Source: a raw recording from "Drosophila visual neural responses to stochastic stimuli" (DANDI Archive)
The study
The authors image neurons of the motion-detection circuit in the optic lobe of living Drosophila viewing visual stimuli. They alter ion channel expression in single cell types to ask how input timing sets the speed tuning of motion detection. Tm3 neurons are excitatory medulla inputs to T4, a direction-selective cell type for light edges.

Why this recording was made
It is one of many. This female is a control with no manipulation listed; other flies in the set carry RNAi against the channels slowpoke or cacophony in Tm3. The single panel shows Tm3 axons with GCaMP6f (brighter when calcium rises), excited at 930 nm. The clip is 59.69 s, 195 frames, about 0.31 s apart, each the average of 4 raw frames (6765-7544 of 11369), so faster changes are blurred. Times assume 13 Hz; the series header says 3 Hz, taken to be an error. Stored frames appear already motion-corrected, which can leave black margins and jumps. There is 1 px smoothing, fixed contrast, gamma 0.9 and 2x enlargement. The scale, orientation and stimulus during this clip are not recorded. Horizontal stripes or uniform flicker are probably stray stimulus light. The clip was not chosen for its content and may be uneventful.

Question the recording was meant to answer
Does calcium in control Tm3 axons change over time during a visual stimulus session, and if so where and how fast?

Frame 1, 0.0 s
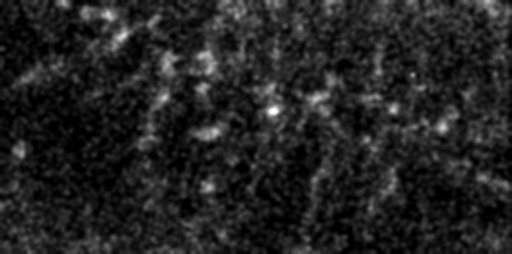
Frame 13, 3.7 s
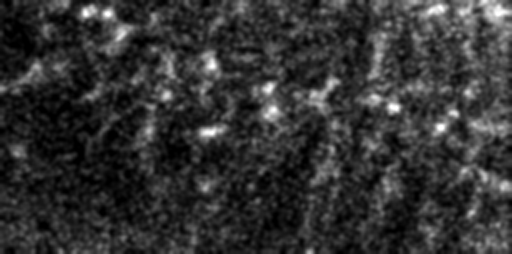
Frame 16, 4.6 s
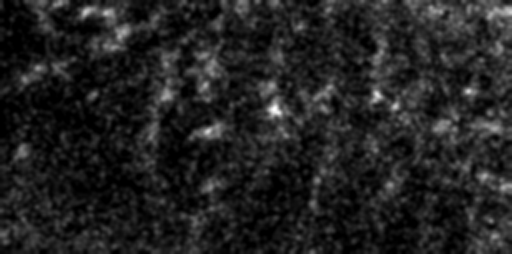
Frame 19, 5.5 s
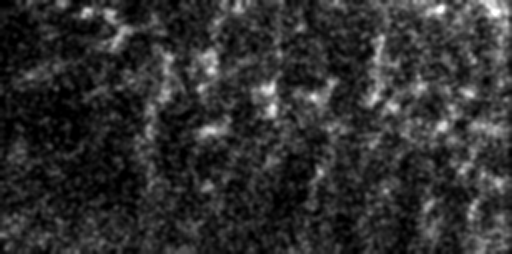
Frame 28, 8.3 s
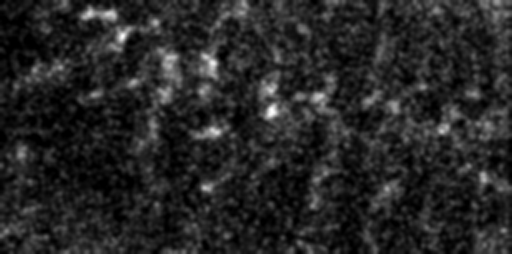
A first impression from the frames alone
Tm3 calcium at one end repeats about every 10 s, and broad transients are largest near that phase. Seen: leading-end rises gather near 5-7, 14-17, 24-27, 35, 45 and 54-57 s (autocorrelation 0.56 at 10 s and 0.51 at 20 s, from the summary). The strong broad rises at 5.5, 16.0, 25.8 and 57.5 s fall in or near these windows. The 32.3 s rise falls outside them and is modest here, although another control fly brightens strongly then. Inference: a slow local input, or slow tissue motion, may set the gain for brief transients shared across the field. A stochastic stimulus alone does not obviously predict a regular 10 s repeat.

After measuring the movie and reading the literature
Ten-second calcium rhythm follows visual stimulus blocks
In one fly, calcium in motion-circuit nerve endings at one side of the image rises about every ten seconds, most likely because the visual stimulus ran in five-second bursts, since stimulus light leaking into the recordings of this fly and two other control flies flickers on the same ten-second schedule.

Two checks could not be run: the stimulus record is not stored and only 60 s of each recording is available. The stimulus cause below is therefore inferred.

Tm3 axons carry light-increment signals towards T4. The first reader noticed that calcium at one end of the band rises about every 10 s, and suggested a slow local input setting the gain of brief transients.

The repeat is real but local. Right-end level rises in 6 of 6 cycles, in 8 of 8 structures measured there as the leading end, while the left end does so in 3 of 6. One further right-side bouton, x 444, is not rhythmic. Lateral motion has no 10 s power, and the rhythm survives removal of motion and dark-pixel signal. Axial motion is untested beyond an ambiguous sharpness proxy.

The likeliest source is the screen. In the darkest pixels, flicker is stronger in the same 5 s windows in 6 of 6 cycles in this fly, 6 of 6 in control 15982406, and 5 of 5 in control 15982605. The two flies cut at the same raw frames share an onset at 2.0 s. Carrying that time back to the third fly's frames with a 10.05 s period predicts 6.52 s; the measured onset is 6.50 s. That period came from two cacophony-RNAi flies, whose whole field brightens for about 5 s in every 10. Three of three control flies thus keep one session clock, which an internal rhythm would not do. The slowpoke-RNAi clip, from the session start, shows no such pattern.

Some measurements pull the other way. After removing dark signals, the right-end match to fly 15982406 is 0.48 against a null of 0.50, and the left end does not match at all. Fly 15982605 has gated flicker but no mean calcium rise. Why only one end of this fly responds is untested; receptive-field position is my guess.

The second claim is weak. Three of five named broad rises fall late in a block; 32.3 s falls at block onset and 57.5 s just after block end. Opposite-end amplitude does not depend reliably on phase (r 0.33, p 0.09). The coupling to the other fly is steeper in phase, as a gain would predict, but that is also when the stimulus is active, so gain cannot be separated from input. Some broad transients also contain stray light.

Boutons left of centre tend to rise after blocks end. This is one fly, post hoc, and absent in 15982406.

The source paper could not be opened. Tm-cell responses to interleaved stimuli and stimulus bleed-through are established. This is an ordinary effect, and nothing is established as new.

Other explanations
Intrinsic 0.1 Hz rhythm or slow local input: would not share a session clock across 3 of 3 control flies or gate dark-pixel flicker; about 2%.
Tissue motion/focus: lateral motion excluded. Axial motion not directly testable; a sharpness proxy correlates -0.60 with the right end (against me), but it is divided by brightness and its 10 s R2 is only 0.08; about 3%.
Stray light alone making the right-end rhythm: dark pixels have no 10 s level change (R2 0.01; 11.35 in vs 11.30 out); about 2%. It does add to brief broad transients such as 16.3 s.
Slow phase-dependent gain (first reader): slope on other3 0.54 in-phase vs 0.28 out (right), 0.49 vs 0.22 (left). This fits gain, but the out phase is when the stimulus is quiet, so the two cannot be separated; about 5% as an addition.
Slowly moving stimulus crossing columns: left end lags 1.5-2 s in the smoothed envelope and sweeps appear in 15982605 and 15982812; about 10%.

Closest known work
Nearest opened: PMC6823504 (passages): Drosophila medulla Mi1 under full-field stochastic flicker, about 13 Hz two-photon; subtracts mild stimulus bleed-through. Differs: continuous 10 min stimulus, voltage/glutamate sensors, no 10 s blocks.
PMC8371135 (passages): Tm9 responses to 2 s flashes interleaved with 4 s background; same principle, other cell type and timing.
PMC13211874 (passages): interleaved edges and ternary noise; no 10 s rhythm in passages read.
PMC7619320, PMC2637539 (openings only): intrinsic infra-slow rhythms in mammals; here the clock is shared across flies.
Left as new: nothing established; only the untested post-block rise at the left end.

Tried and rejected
Intrinsic rhythm, lateral motion and stray light alone rejected for the right end. My first test of 15982605 by mean level found no 10 s component (R2 0.01) and I first counted it as negative; the flicker test at the predicted phase reversed this for the stimulus but not for mean calcium. Left-end gating test failed: p 0.26. A 17-frame overlap of 15982605 with main, r 0.64, is too short to weigh. First shift script failed, redone; it recovered an imposed (3,-2) px shift as (3.2,-1.9). Processing: 4-frame averaging (0.31 s) can blur or alias fast flicker but would not create the same 10 s gating in several flies; averaging, 1 px smoothing and fixed contrast are uniform in time. The 60 s excerpt gives only six cycles.

